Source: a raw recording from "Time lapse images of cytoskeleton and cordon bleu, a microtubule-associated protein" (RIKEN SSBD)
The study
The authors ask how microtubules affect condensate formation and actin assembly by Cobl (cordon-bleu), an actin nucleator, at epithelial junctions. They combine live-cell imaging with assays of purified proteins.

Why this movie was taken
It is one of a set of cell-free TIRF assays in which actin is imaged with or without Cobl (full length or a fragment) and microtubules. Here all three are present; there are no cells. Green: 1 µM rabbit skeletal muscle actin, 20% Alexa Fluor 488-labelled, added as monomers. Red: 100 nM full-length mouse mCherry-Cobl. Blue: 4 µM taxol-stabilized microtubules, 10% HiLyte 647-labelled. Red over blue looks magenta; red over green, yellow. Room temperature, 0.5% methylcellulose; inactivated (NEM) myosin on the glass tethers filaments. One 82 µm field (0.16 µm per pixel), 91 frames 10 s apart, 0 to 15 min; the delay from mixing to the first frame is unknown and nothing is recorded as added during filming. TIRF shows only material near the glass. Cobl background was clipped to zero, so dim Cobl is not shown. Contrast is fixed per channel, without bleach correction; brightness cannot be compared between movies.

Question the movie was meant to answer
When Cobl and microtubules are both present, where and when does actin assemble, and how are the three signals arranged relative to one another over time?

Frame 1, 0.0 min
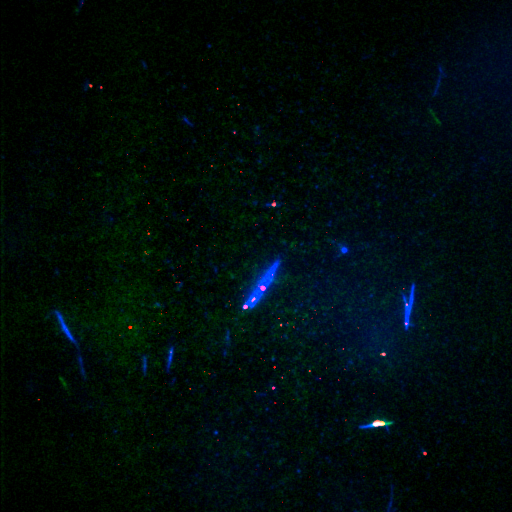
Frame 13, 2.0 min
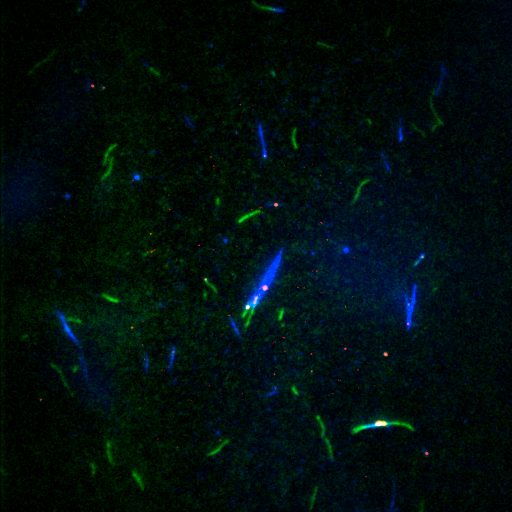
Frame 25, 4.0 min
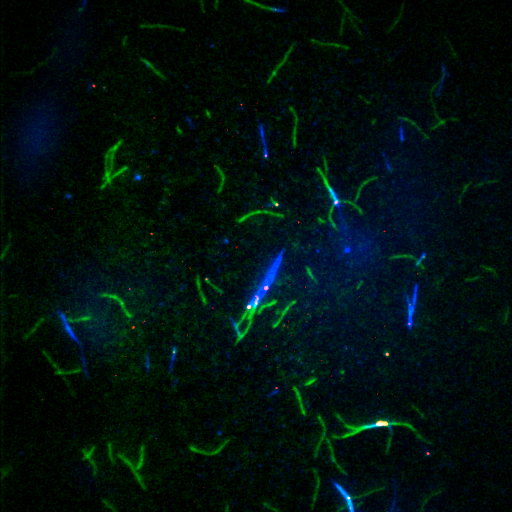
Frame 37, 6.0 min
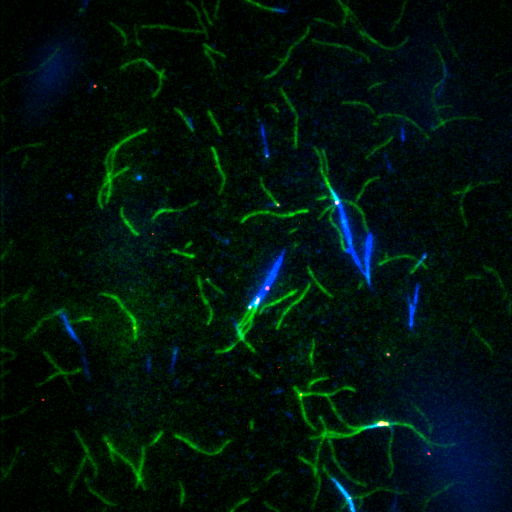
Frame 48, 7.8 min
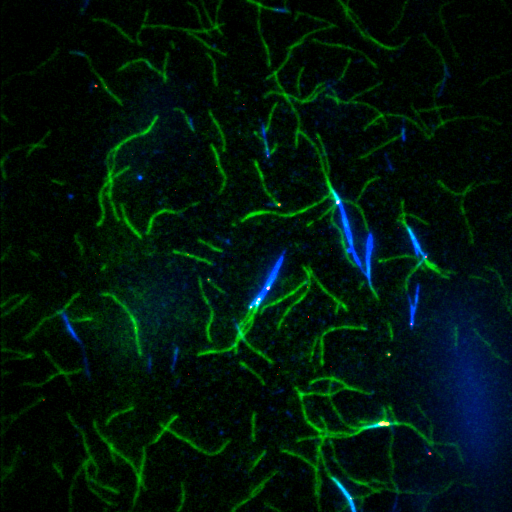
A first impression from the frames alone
Material above the glass drifts in one common direction, and later masses drift faster. Seen: every blurred mass that can be followed moves toward the same (upper) edge of the field. The left and right masses travel tens of µm over about 5 min, roughly 5-15 µm/min. Those at 12.0-12.8 and 14.5-15.0 min cover roughly 20-30 µm in under a minute. Glass-bound structures shift only about 1 µm overall. Established: diffusion of such large bodies in methylcellulose would be slow and without a shared direction. Inference: a slow bulk flow (evaporation, a leak or convection) carries microtubule-actin complexes over the surface, possibly speeding up or carrying later masses higher above the wall. It could supply the late landings and bias their orientation. The notes treat only the last such patch, as an isolated drifting mass.

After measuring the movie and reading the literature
Sample fluid flows and speeds up during filming
In this one film, 14 of 14 trackable out-of-focus microtubule clumps drift toward the same edge, and the drift grows about ten-fold over the first 11-12 minutes, most likely because the liquid in the chamber is flowing rather than because of anything actin, Cobl or microtubules do.

In this cell-free assay actin filaments grow on glass beside microtubule bundles while larger, blurred microtubule masses pass above. The first reader said that the masses all move toward the top of the field and that later ones are faster. Both hold in this film. No second film could test it, and neither height nor the driver of the motion could be measured.

Of 16 tracked masses, 15 move up; the exception sits on a fixed bundle. Leaving out two contaminated tracks, it is 14 of 14. The two halves of the field, measured separately, move up in 73 of 83 usable frame pairs, and the sign flips when the film is reversed. Structures on the glass shift only about 1 µm, sideways, so the stage is not responsible.

Typical speed rises from about 2 to 35 µm/min. The late values rest on two masses per bin, and after about frame 70 the speed levels off or falls. Most masses, 11 of 14, also speed up while in view; 3 do not. Time predicts 64% of the variation in log speed and blur width none, so a greater height of later masses is an unlikely main cause, though width is an imperfect guide to height.

The clock needed checking, because actin growth and mass steps both jump, mainly every ninth interval, while image noise does not change. The 10 s spacing is probably uneven. Yet actin growth speed stays at 1.4-1.6 µm/min throughout, and artificially skipping frames raises that reading. A stretched clock therefore cannot explain a ten-fold rise.

The best explanation is bulk flow of the sample. Evaporation or a leak is inference: the record does not describe the chamber and the paper could not be read. A published open flow cell loses about 0.1 nL/s (PMC7737957). If this chamber were similar, that would give the early speeds but about ten times too little for the late ones.

Effects on the biology are small or untested. One bundle lands at frame 82 with its blurred end downstream. Landed objects lean weakly toward the flow (11 of 18, p=0.02, post hoc). Actin is barely aligned and does not grow preferentially downstream.

This is real motion and a useful caution about late landings and frame timing in this film, but it is most likely a chamber artefact, not a cytoskeletal result.

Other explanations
1. Stage drift: rejected (<3%); fixed structures move ~1 µm, perpendicular and slowing.
2. Unrelated masses appearing and vanishing: rejected as a general account (<3%): continuous kymograph streaks, sign control by reversal, few matches after shuffling. A few late steps may be mislinked at 10 s sampling.
3. Later masses higher in a steady shear flow: about 10% as main cause. Against: acceleration within 11 of 14 masses and no dependence on blur width. For: 3 of 14 do not accelerate, height is unmeasured, and the fastest masses are few.
4. Stretched time base: rejected as cause of the ten-fold rise (<3%), by actin growth speed with positive control. Uneven steps probably explain part of the frame-to-frame jumps; correcting for them lowered displacement scatter only slightly (0.79 to 0.72 and 0.89 to 0.84).
5. Active contraction or pulling by actin: unlikely (<4%); inactivated myosin, no movement of the fixed network.
6. Thermal convection or levelling after loading: not excluded as driver (together about 30%). Levelling alone should decay, which fits poorly with a rise.

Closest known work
PMC7737957 (passages opened): thin microscopy flow cell; an open inlet evaporates (~0.5 µL/h, ~0.1 nL/s) and draws a small residual flow. Same: unintended flow in a glass chamber. Differs: described as small and negligible, no acceleration, no cytoskeletal cargo. What is left as new is only that this film shows such a flow, and that it rises.
PMC6195624 (passages opened): earlier Yano/Tsukita TIRF chamber with 80 µm tape; no flow in the passages read; may not be the chamber used here.
PMC9682619 (listing only): evaporation-driven flow in sessile droplets; same physics, different geometry.
PMC4421749, PMC12402178 (listings only): tau and anillin actin-microtubule co-organization; no flow in the listings.

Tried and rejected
Cross-correlation with a fixed background locked onto static bundles early on; replaced by a rolling-median background. Green out-of-focus signal showed no motion, so flow is measured in blue only. Tracks moving under 4 µm were dropped and two contaminated ones removed after inspection. Acceleration was first shown on six chosen tracks; the full count is less uniform. Shared jumps looked like pulsed flow, but actin turn-on jumps too. Glass drift as a third clock correlates weakly (rho 0.35, p=0.03). Strong alignment of actin and downstream growth: not found.
Raw data handling: 8-bit scaling, fixed contrast and smoothing cannot create directed motion; blue gamma was inverted before measurement. TIRF is a thin projection, so depth is lost and only masses near the glass are counted. Dropped or uneven frames in the deposited film are likely and affect step sizes, not direction.

